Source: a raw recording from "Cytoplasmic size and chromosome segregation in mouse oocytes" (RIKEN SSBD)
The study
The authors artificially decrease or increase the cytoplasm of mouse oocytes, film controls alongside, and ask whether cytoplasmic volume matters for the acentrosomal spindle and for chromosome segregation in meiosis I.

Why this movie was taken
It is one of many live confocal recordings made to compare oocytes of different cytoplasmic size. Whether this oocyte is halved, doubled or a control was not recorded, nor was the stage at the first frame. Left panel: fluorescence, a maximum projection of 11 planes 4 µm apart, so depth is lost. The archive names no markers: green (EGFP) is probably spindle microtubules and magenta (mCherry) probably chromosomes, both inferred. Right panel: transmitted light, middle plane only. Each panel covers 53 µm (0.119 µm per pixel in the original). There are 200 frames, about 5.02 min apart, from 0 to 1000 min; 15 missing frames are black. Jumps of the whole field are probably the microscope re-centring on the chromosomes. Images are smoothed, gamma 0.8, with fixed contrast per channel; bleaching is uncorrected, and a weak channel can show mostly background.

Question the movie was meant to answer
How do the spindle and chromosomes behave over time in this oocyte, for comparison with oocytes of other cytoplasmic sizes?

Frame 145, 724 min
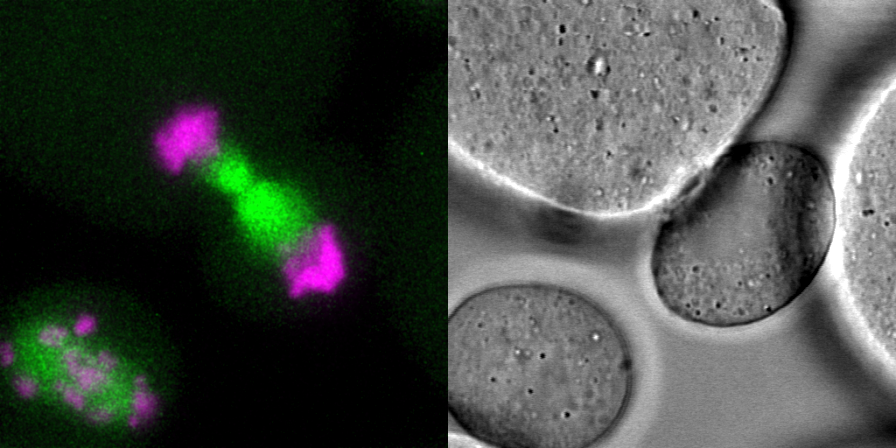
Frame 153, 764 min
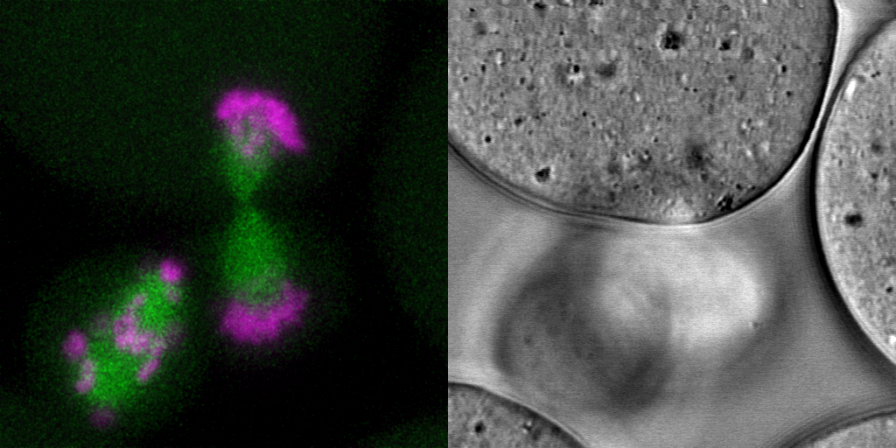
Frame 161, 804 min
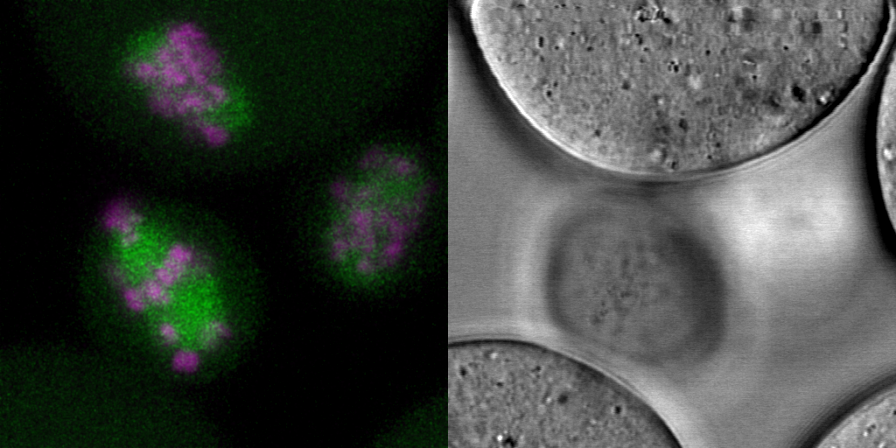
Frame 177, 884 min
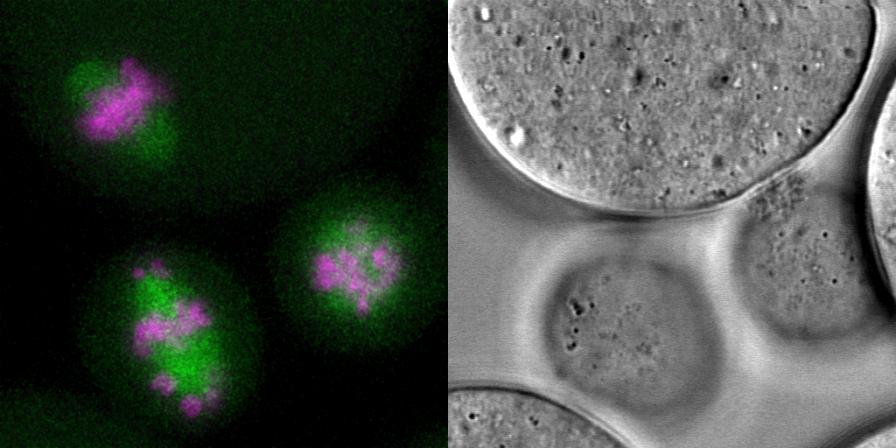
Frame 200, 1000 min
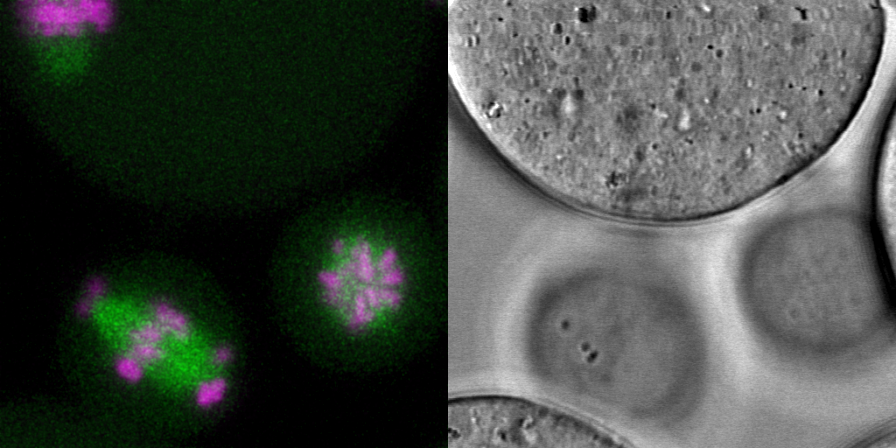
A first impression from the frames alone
A probable polar body builds a bipolar spindle, but chromosomes stay stranded at both poles for hours. Seen: from 764 min the small cell holds two microtubule lobes with a partial central band. From at least 804 to 1000 min, chromosomes also sit at both outer ends, about 18 µm apart. The band persists while the spindle swings, so a change of viewing angle does not explain the stranding. The first oocyte also had one bivalent beyond each end of its spindle at 427 min, but had gathered most into a band by 508. Inference: a tiny cytoplasm permits bipolar assembly but lacks something needed for congression, such as chromokinesin force, correction of polar attachments or pole organisation. This could be an extreme small-cytoplasm case inside a study of cytoplasmic size. Syntelic or pole-locked chromosomes would also fit.

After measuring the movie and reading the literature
Polar bodies keep chromosomes stuck at spindle ends
In one movie, both of the tiny discarded cells that could be followed built a two-ended spindle with a central row of chromosomes but kept a few chromosomes at the ends for hours, while the egg that made one of them lined up all the chromosomes that could be seen; the cause was not tested.

What could not be tested comes first. There is no z-stack, kinetochore marker or perturbation here, so why the chromosomes stay is unknown, and my attempt to measure the gap to the cortex failed.

After meiosis I a mouse oocyte discards half its chromosomes in a small polar body. In this movie two polar bodies could be followed as they built a new spindle, and 2 of 2 kept chromosomes at the spindle ends.

In cell X some chromosomes are at the tips by 720 min, a central band forms by about 800 min, and end groups remain to 1000 min. One end carries signal in 36 of 36 usable frames and both in 31 of 36, about 16.8 µm apart. The arrangement survives a swing of about 66°. A neighbouring oocyte plate gives zero end signal in 11 of 11 frames. The steady separation and lasting band argue against a slow anaphase. The ends are not wholly fixed: one falls from 14% to 5% of the signal around frame 173, suggesting one or two chromosomes joined the band.

Cell C is more informative because its birth is on film. Its last frames look like clean rosettes, but these are end-on views. Chromosomes lie on opposite sides of the main mass in 8 of 25 frames, most clearly at 191, 193 and 194. Its mother oocyte, from the same anaphase at about 683 min, gathered its scattered chromosomes and had a clean plate by frame 170. An oocyte in another movie also began meiosis II with one chromosome beyond each pole, but cleared them within about an hour. Chromosomes at the ends are an ordinary start; their persistence is the unusual part.

Evidence against a general rule: polar bodies in two other movies do something else, with spread or clumped chromosomes and no clear bipolar spindle, and the third ends too early. Evidence against simple wedging: C's spindle is about 13-15 µm, no longer than the oocyte's, although X's 17-20 µm spindle nearly fills its cell. Poor condition of the polar body is at least as likely as size.

Projection could not create X's pattern, but it hides end chromosomes in end-on views and could inflate a few tilted C frames.

The nearest paper opened is a review of polar chromosomes with delayed alignment, mainly in human mitosis. What is left as new is this behaviour in first polar bodies beside an oocyte from the same division. I found no such report. The source abstract is silent and its full text was out of reach. This is a modest new case of a known kind.

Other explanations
1. General poor condition of polar bodies (weak kinetochores, energy, motors), not size: about 0.4. For: L4 and L6 polar bodies are disorganised. Against: X and C keep strong spindles and form plates. Untested.
2. Wrong chromosome content from anaphase I (single chromatids or damaged dyads): about 0.15. Against: some end chromosomes look like doublets (frames 184, 198), and C's mother plate is clean. Not resolved without kinetochore labels.
3. Merely slower congression, still under way at the end of filming: about 0.15, and compatible with the partial loss at one end of X. X has had ends for about 280 min without full clearance.
4. Projection illusion: under 0.05 for X, about 0.15 for C (tilted views).
5. Slow anaphase or a second division: under 0.05; the band stays and separation is steady at 15.4-17.8 µm.

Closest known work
Nearest: PMC9101661 (opened, passages), a review of polar chromosomes near and often behind spindle poles with delayed alignment. Same: geometry and delay. Differs: mainly human somatic mitosis. Left as new: that polar bodies can show it for hours while the same-anaphase oocyte aligns.
PMC12540731 (opened, passages): RPE-1 cells with CENP-E inhibited keep polar chromosomes at centriolar poles; notes that oocytes need CENP-E for congression. Differs: drug or depletion, somatic cells.
PMC7253481 (opened, passages): mouse MII spindles bipolarise fast with cytoplasmic support; misaligned chromosomes after Prc1 loss. Differs: oocytes; no polar body congression in the passages read.
PMC12800424 (opened, passages): DNA-to-cytoplasm ratio and mitotic errors in mouse embryos. Differs: embryos.
PMC3179692 (opened): no passage matched the polar body terms searched.
PMC4728387 (abstract only): cytoplasm sets meiotic spindle size.
No paper on congression inside first polar bodies was found; the searches cover open papers' titles and abstracts only.

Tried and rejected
Uniqueness to X: rejected; C shows outlying chromosomes on opposite sides in 8 of 25 frames. C as a counter-example because its last frames look like clean rosettes: rejected; these are end-on views. Projection artefact for X: rejected by axial profiles over a 66° swing and a 0% oocyte control. Complete absence of exchange: not upheld; one end falls from 14% to 5%. Cortex-gap measurement: failed. Automatic end fraction for C: unreliable. X's mother oocyte: unresolved because the field jumps around frames 128-138. The MI comparison at 427 min was not used, since MI and MII differ.

